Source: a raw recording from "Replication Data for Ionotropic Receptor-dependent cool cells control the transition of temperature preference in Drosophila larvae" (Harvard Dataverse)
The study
The authors ask how temperature sensing relates to the temperatures that Drosophila larvae prefer at different ages, focusing on the dorsal organ cool cells (DOCCs): three sensory neurons per side of the head, each with a dendrite bulb.

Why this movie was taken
It is one of 21 calcium recordings made to compare DOCC signals at 72 and 120 h after egg laying. This is a live 72 h (early third-instar) larva, Ir21a-Gal4;UAS-GCaMP6m, its head held in PBS between slide and coverslip. Grey is GCaMP6m fluorescence (brighter = more calcium) plus probable cuticle or tissue autofluorescence; not all DOCCs need be in view. Single panel, maximum projection of a z-stack, 0.298 µm/pixel; 86 frames, 2.36 s apart, 0 to 200.2 s. Nominal protocol: about 26 °C for 0-30 s, cooling towards 14 °C at 30-60, 90-120 and 150-180 s (about frames 14-27, 39-52, 65-77), each followed by rewarming. The actual temperature trace is unknown and may be offset by several seconds. Slightly blurred, fixed contrast, no motion correction: movement or focus shifts can also change brightness.

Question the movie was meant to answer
Does fluorescence in the labelled cells change during the temperature cycles, and if so when, in which direction and how repeatably?

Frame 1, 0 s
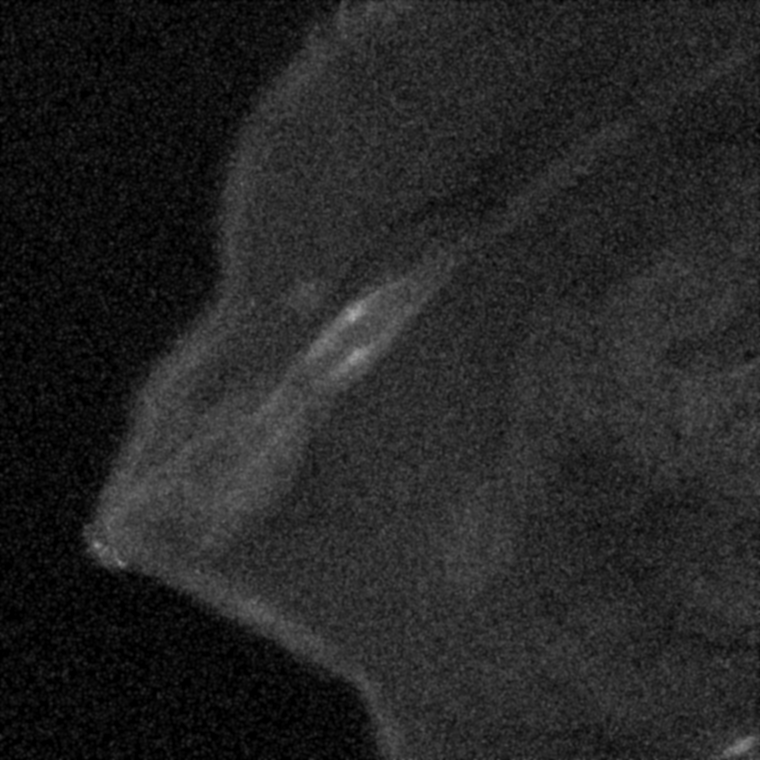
The system is a pair of thermosensory organs at the tip of the larval head. In each dorsal organ, three cool cells send a dendrite with a bulb-like ending toward the surface and an axon toward the brain. Other work shows that these neurons need the receptors Ir21a, Ir25a and Ir93a to sense cooling. Cooling depolarises them and raises calcium, warming suppresses them, and they adapt at steady temperature, so they report mainly the direction of change. The larva can use that signal to steer away from cold. Here Ir21a-Gal4 drives GCaMP6m, and three cooling steps will test whether calcium rises, how closely it follows temperature and whether the response repeats.

At the nominal 26 °C hold, the labelled cells appear to be at a low baseline. Two modest bright spots lie within a spindle of tissue behind the head tip, from which a faint strand runs back into the body, probably a nerve. The spots could be cool-cell bodies, but one still frame cannot separate resting GCaMP from autofluorescence. A faint round patch beside the spindle, nearer the cuticle, is another candidate. The bright points at the very tip are probably cuticular. No strongly active soma or dendrite bulb stands out, as expected of adapted cells before cooling, though dim or out-of-focus cells could be missed.

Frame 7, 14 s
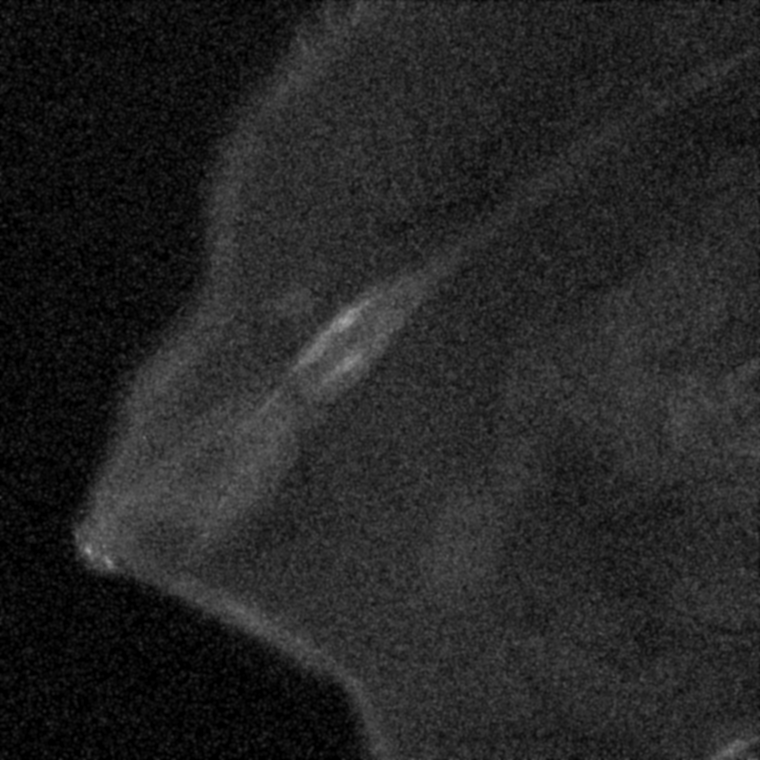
The labelled cells remain at rest through the first half of the nominal warm hold, with no calcium rise. The two spots in the spindle stay modestly bright, and the faint round patch nearer the cuticle does not light up. This fits cool cells adapted to a steady temperature, where probably little calcium enters through the Ir21a-dependent pathway. GCaMP6m reports calcium rather than spikes, and at one volume every 2.4 s brief or weak activity could go unseen, so the cells are not necessarily silent.

The larva's head slides by only about 2 µm, carrying spindle and cuticle together. Meanwhile the lower spot dims steadily, by about 15%, while its neighbour loses only a few per cent and the spindle around them does not change. That is a drift and not frame-to-frame flicker. It could be resting calcium settling or a slow loss of focus on that one spot, and these frames cannot tell which. The interval therefore sets a baseline: a cooling response should be a rise well beyond this drift and not simply follow head movement. Whether the spots are cool-cell bodies remains open.

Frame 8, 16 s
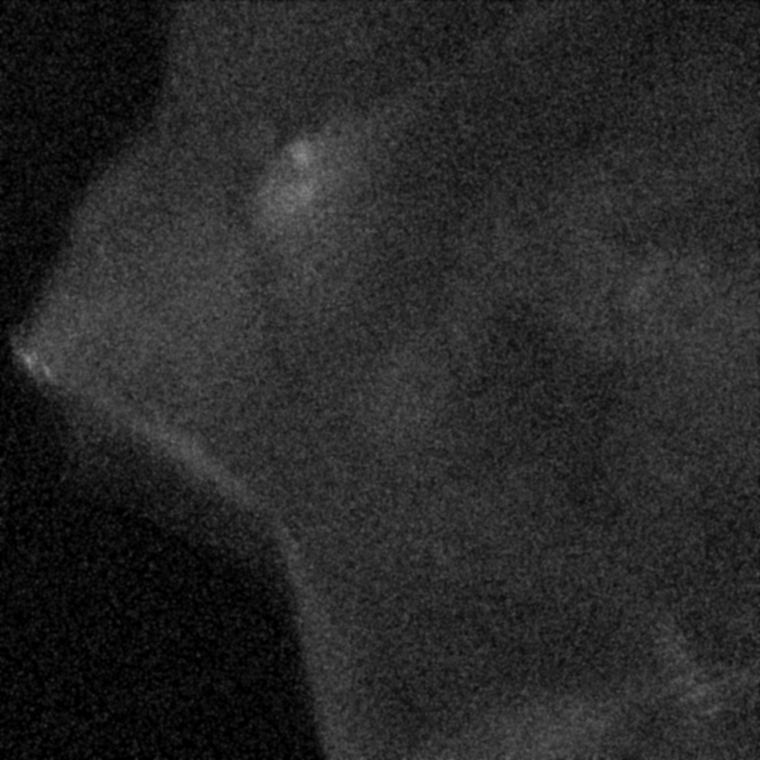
The larva's head makes an abrupt movement, and no calcium response can be separated from it. Within one sampling interval the tip, cuticle and internal tissue shift together, with a slight rotation, and the organ is carried nearly 50 µm, much farther than the earlier slide. Body-wall or head muscle contraction, or its release, is probably responsible, although slippage of the restrained animal is possible. The movement precedes the nominal cooling, so it is not good evidence of cold sensing.

The organ keeps its distance from the head tip, about 100 µm, so it is probably the same structure displaced whole. Its outline, however, is lost: one spot remains compact, the other spreads into a smear, and the strand running back has nearly vanished. Surrounding tissue detail also blurs, so motion or defocus while the stack was being taken explains the rounder cluster better than a true change in the organ's shape, though tilt is possible. The spots are dimmer than before, as blurring would make them, so nothing here suggests calcium entry or helps to identify them as cool cells.

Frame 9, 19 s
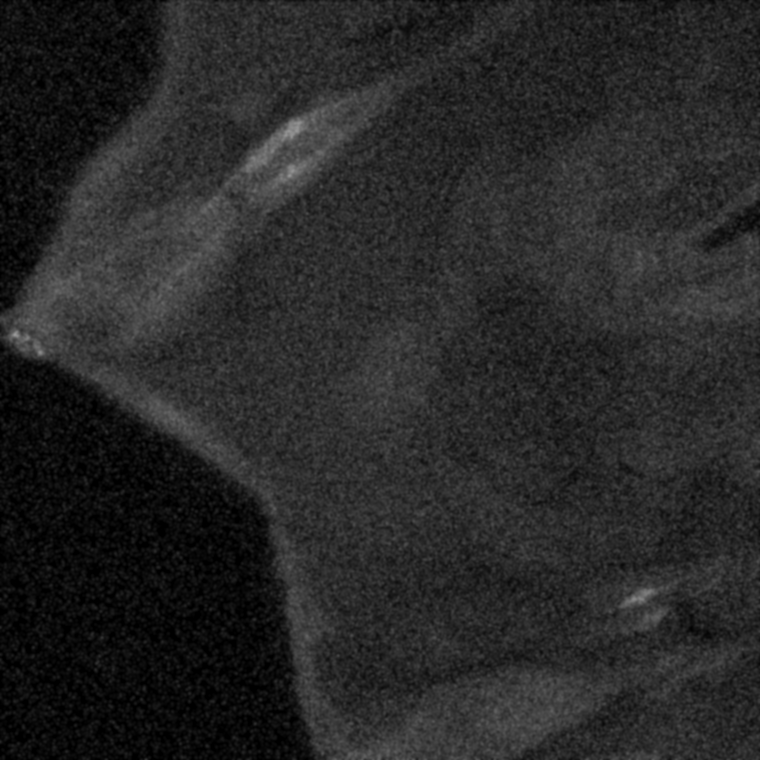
The larva's head moves again, and the organ's long, tapered shape returns within one sampling interval. The two spots become parallel streaks, and the nerve-like strand behind them is visible again. This quick reversal suggests the compact shape at 16 s was a passing deformation, tilt or motion blur within the stack. Head or body-wall muscles probably pull on the organ and its nerve.

A faint band now runs from the spindle toward the head tip. It could be the dendrite bundle, although muscle or other tissue is possible. If it is the bundle, my earlier reading of the tip points as cuticular is less secure, since some could be dendrite bulbs, but the band cannot be followed all the way to them.

On the other side of the head, a second pair of streaks sharpens in its own faint spindle, perhaps the opposite dorsal organ. Both spindles sharpen together during movement and before nominal cooling, so refocusing explains this better than a calcium rise.

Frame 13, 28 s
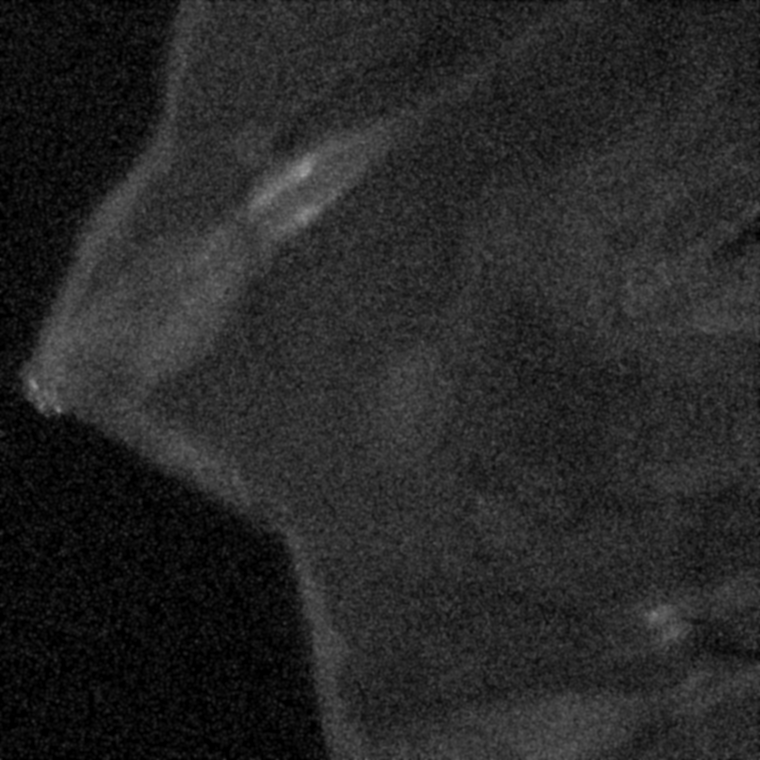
The labelled cells stay at baseline to the end of the nominal warm hold, while the larva's head keeps moving. The two streaks beside the nerve-like strand hold roughly the same brightness throughout, and the faint round patch nearer the cuticle stays dim. That fits cool cells still adapted to steady warmth, with neither cooling nor the head movements producing a detectable calcium rise.

The head moves little at first, then shifts more strongly by 28 s, carrying tip, spindle and cuticle together. The spindle looks shorter and blunter, and the opposite pair of streaks rounds into a compact cluster. Muscle contraction or relaxation probably changed the organs' tension or tilt, so these shapes are poor indicators of activity.

The band toward the tip now looks like the edge of a broad, diffuse wedge, which weakens my suggestion that it is the dendrite bundle; muscle or other autofluorescent tissue is at least as likely.

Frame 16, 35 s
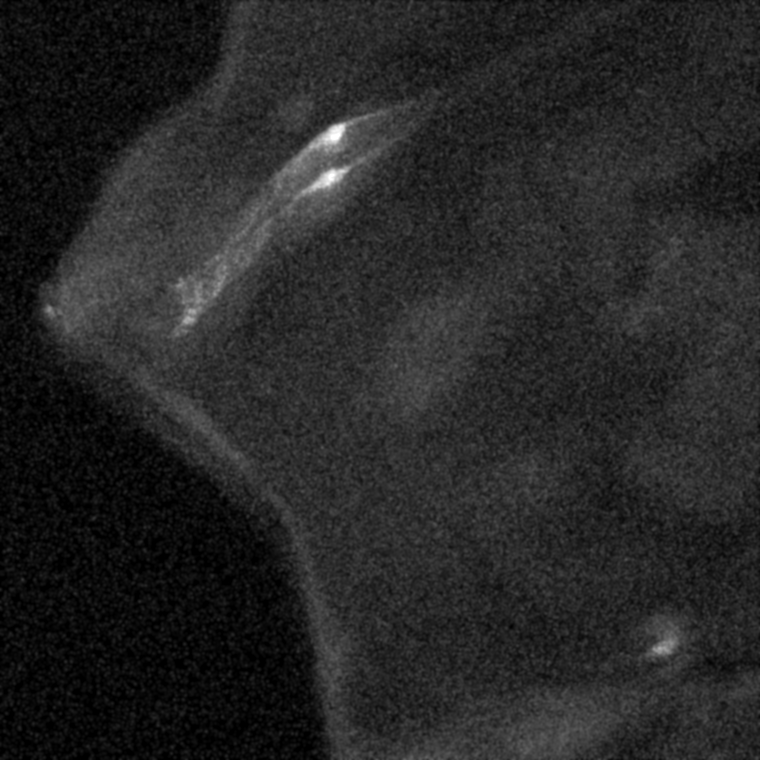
The cool cells have switched on: calcium climbs in them as the nominal cooling begins. The two spots brighten by 31 s and are well above baseline at 33 and 35 s, even as the head moves. Each tapers into a process toward the tip and another toward the nerve, the bipolar form of sensory neurons, so they are very probably cool-cell bodies. A third is not resolved.

The dendrites light up too, faintly at 31 s and then clearly to brighter, probably bulb-like endings short of the head tip. Cooling probably opens the Ir-dependent pathway there, and depolarisation spreads to the soma, where voltage-gated channels may add calcium; sampling is too slow to order these steps.

Sharper focus may contribute, but cuticle and the round patch do not brighten similarly, while the opposite pair brightens modestly. Movement smears the somata at 33 s and probably frays the endings at 35 s.

The 28 s note doubted the dendrite bundle too strongly: dendrites run along that band, and the tip points, which stay unchanged, are probably cuticular.

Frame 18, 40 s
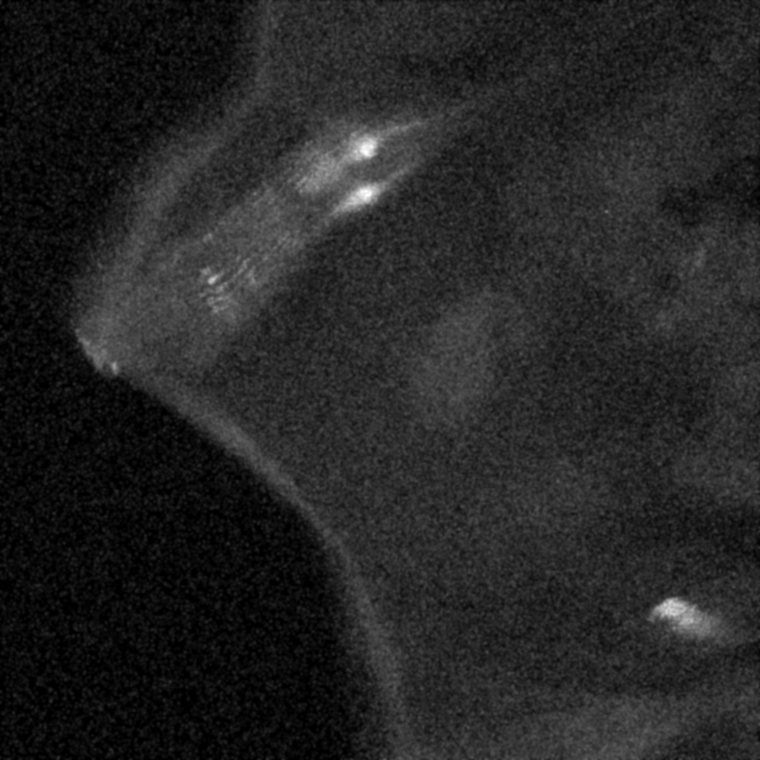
The cool cells hold their calcium high as the nominal cooling continues, with no sign yet of adapting, as expected if cold-evoked depolarisation persists while temperature is still falling. Both somata stay well above baseline at 38 and 40 s, but do not clearly climb further.

A steadier moment at 38 s shows the wiring: two straight, unbranched dendrites run to swollen endings short of the head tip, and axons run back into the nerve. This confirms that the frayed endings at 35 s were movement smear. The lower ending is brighter and already looks double, so it may hold two bulbs. A dim swelling, far weaker than the two bright somata, also widens the upper dendrite just tipward of its soma; it may be a third cell that has barely responded. By 40 s the head has swung again during the stack, breaking the dendrites into repeated stripes, so their apparent dimming is not a calcium fall.

The opposite pair is now clearly brighter, with a nerve-like strand behind it at 38 s. Both dorsal organs are therefore probably responding, although refocusing may contribute there, and no third cell is resolved on that side.

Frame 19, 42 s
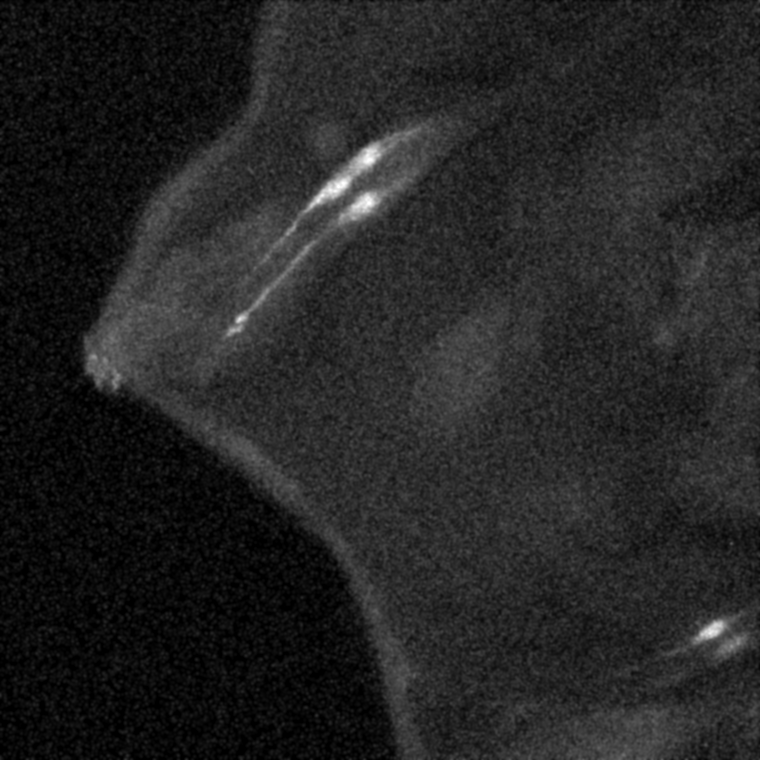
A further cool cell joins the response while the first two stay strongly active well into the nominal cooling. The dim swelling tipward of the upper soma is now about as bright as that soma and tapers into the upper dendrite, so it is probably a third cell body. The smeared patch there at 40 s may have been the same cell. Because the organ was in clear view at 38 s, when this swelling was still weak, its calcium has probably risen some 8-10 s after that of its neighbours. A head shift during the stack could also record one soma twice, so this needs to persist.

The dendrites return as straight, continuous processes within one sampling interval, supporting the reading that their striped dimming at 40 s was movement. The two earlier somata are about as bright as before, so sustained cold-evoked calcium entry explains this better than a new rise in them. The lower dendrite still carries its doubled ending. The upper dendrite now fades before any clear ending, perhaps because it leaves focus or because the third cell's own dendrite is shorter.

In the opposite organ, two somata separate again and faint dendrites emerge, strengthening the case for a bilateral response, though focus also improved there.

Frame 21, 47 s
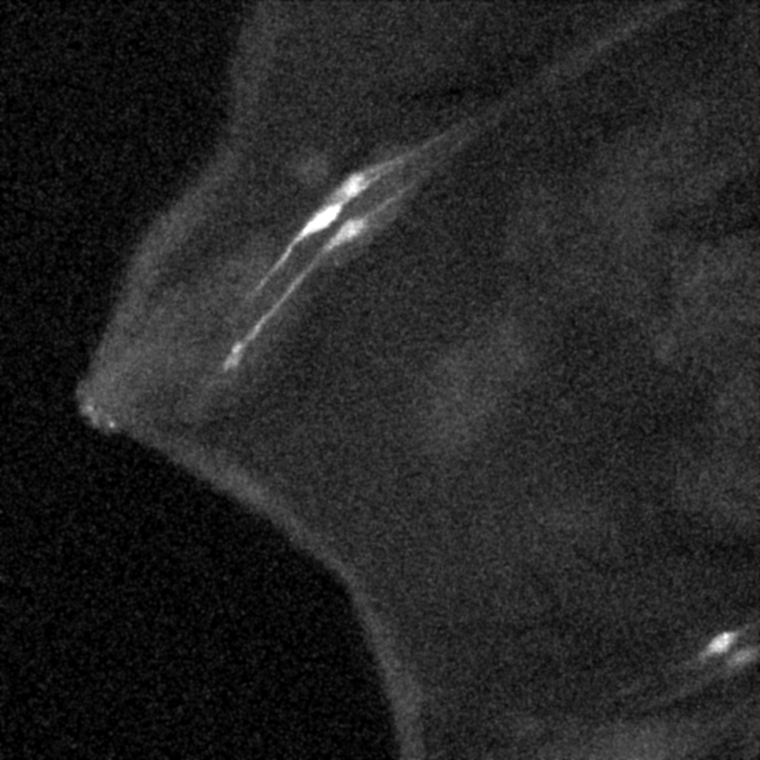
The cool cells stay strongly active as nominal cooling continues, and at least three now appear to respond in this organ. The tipward swelling keeps its place in line with the upper soma at 45 and 47 s while the head shifts, so it is very probably a third cell and not the movement duplicate I considered at 42 s.

This late starter becomes the brightest, and the first stretch of its dendrite brightens too, whereas the lower soma dims slightly. In other work each dorsal organ has two A-type cool cells and one B-type; the B-type lies farthest forward, tends to have a shorter dendrite, needs a lower temperature and responds more slowly (PMC11459462). Position and timing therefore make this cell probably the B-type, with the first two the A-type pair. Its higher brightness may reflect more calcium, more GCaMP or better focus. The doubled ending also persists, favouring two neighbouring bulbs over displacement, although which cell supplies the second is unclear.

Axons now converge behind the somata into a nerve traceable well back toward the brain, probably because the organ tilted into better focus. The opposite organ also remains bright, mainly in one soma, so the response still appears bilateral.

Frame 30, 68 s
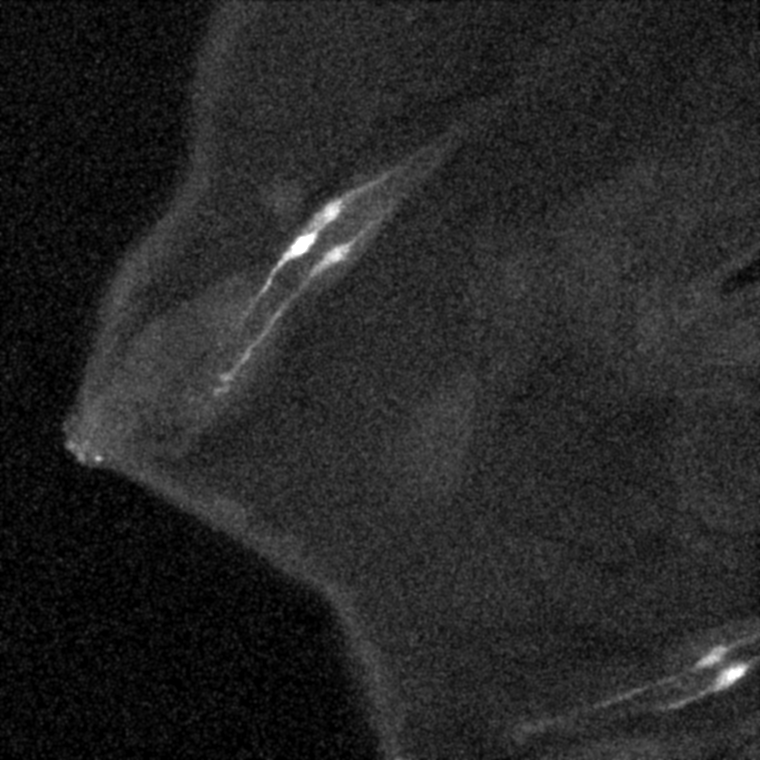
The cool cells keep calcium high through the rest of the nominal cooling and have not returned to baseline by 68 s, about 8 s into nominal rewarming. All three somata in this organ stay bright and hold their arrangement as the head drifts, which supports the third cell. The persistence probably combines a delayed real temperature change with slow calcium clearance and GCaMP6m decay, so it does not show that the cells ignore warming.

The paired sensory endings, still distinct and so favouring two bulbs, dim by 66-68 s while the somata change little. Cold-evoked entry may be closing at the endings first, where the small volume could clear calcium quickly, but the organ tilts then and the nerve behind it also fades, so focus could explain this.

In the opposite organ, the previously weaker soma becomes the brighter and long dendrites appear as the organ shifts. That is more likely refocusing than new activity, but it confirms active cool-cell anatomy on both sides.

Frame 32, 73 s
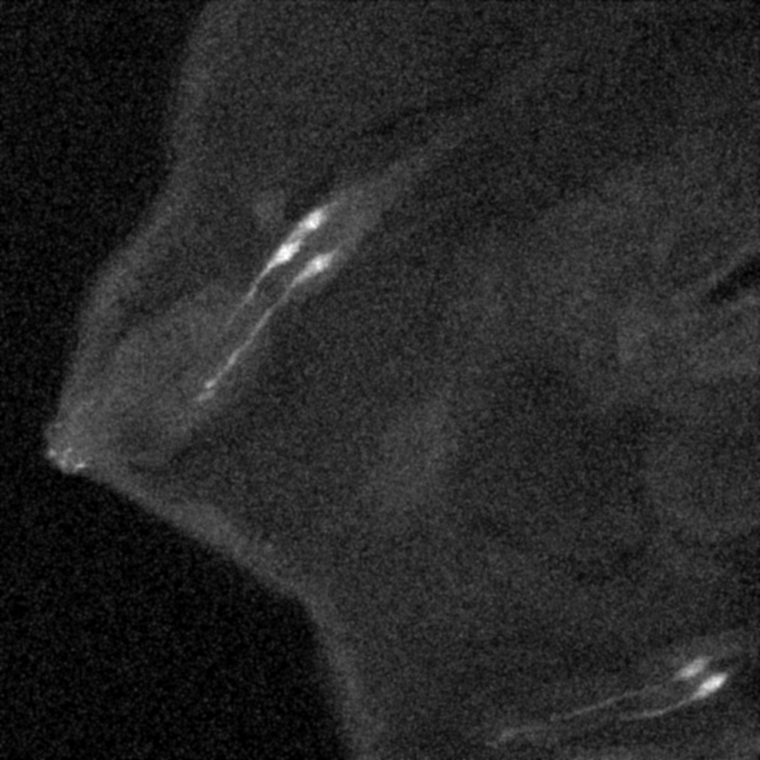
The cool cells may be starting to switch off, about 13 s into nominal rewarming, but calcium is still well above the warm baseline. The tipward soma, the brightest until now, loses its intense core by 73 s, and its dendrite fades slightly. The soma behind it and the lower soma also slip, by roughly a tenth, so the decline is shared by all three cells. In the opposite organ the brighter soma dims more clearly. If temperature at the head is now rising, the Ir-dependent conductance should close, letting pumps and exchangers clear calcium while GCaMP6m releases it with a further lag.

The axons behind all three cells blur into a diffuse strand as the head slides forward, so a changed focal plane could explain some of this small fading. The paired endings remain visible and do not dim further, which weakens my 68 s suggestion that calcium entry was closing there first. A continued fall in both organs, with the head steady, would make deactivation convincing.

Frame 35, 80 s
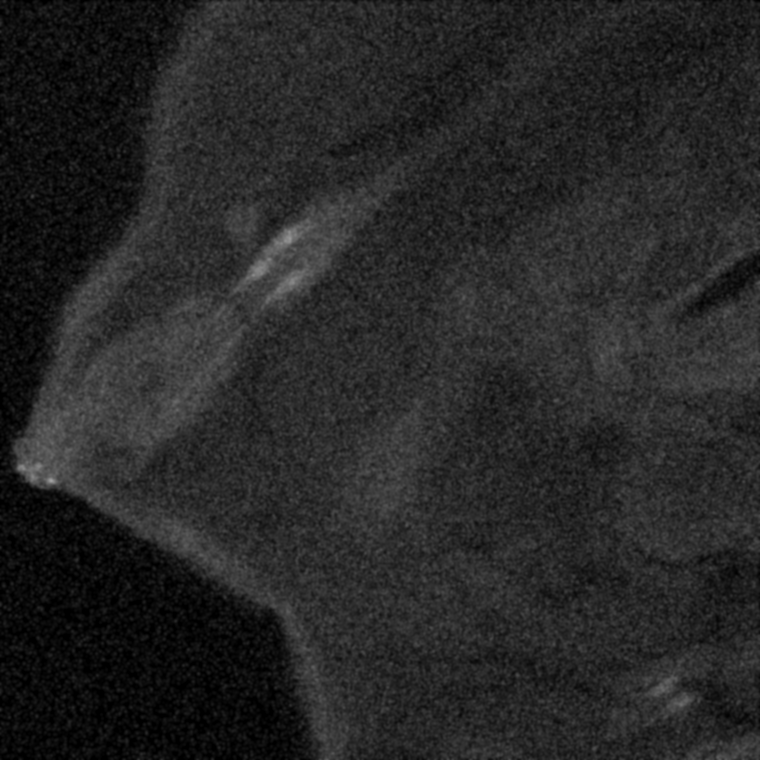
The cool cells are switching off: calcium falls from well above baseline to near the warm-hold level within about 7 s. All three somata in the nearer organ dim step by step from 75 s, and both somata in the opposite organ fall in parallel. The dendrites and paired endings fade too, and are no longer distinguishable from surrounding tissue by 80 s. The head drifts and some blur is likely, but the tip points, cuticle and round patch keep their brightness, so focus alone cannot explain a bilateral loss.

Warming probably closes the Ir-dependent conductance, ending depolarisation and voltage-gated entry while pumps clear calcium. Because the fall is this quick once under way, slow clearance and GCaMP6m decay, which I suggested at 68 s, explain little of the long plateau; delayed rewarming at the head is more likely. The dim somata left resemble the original two spots, supporting those as resting cool cells.

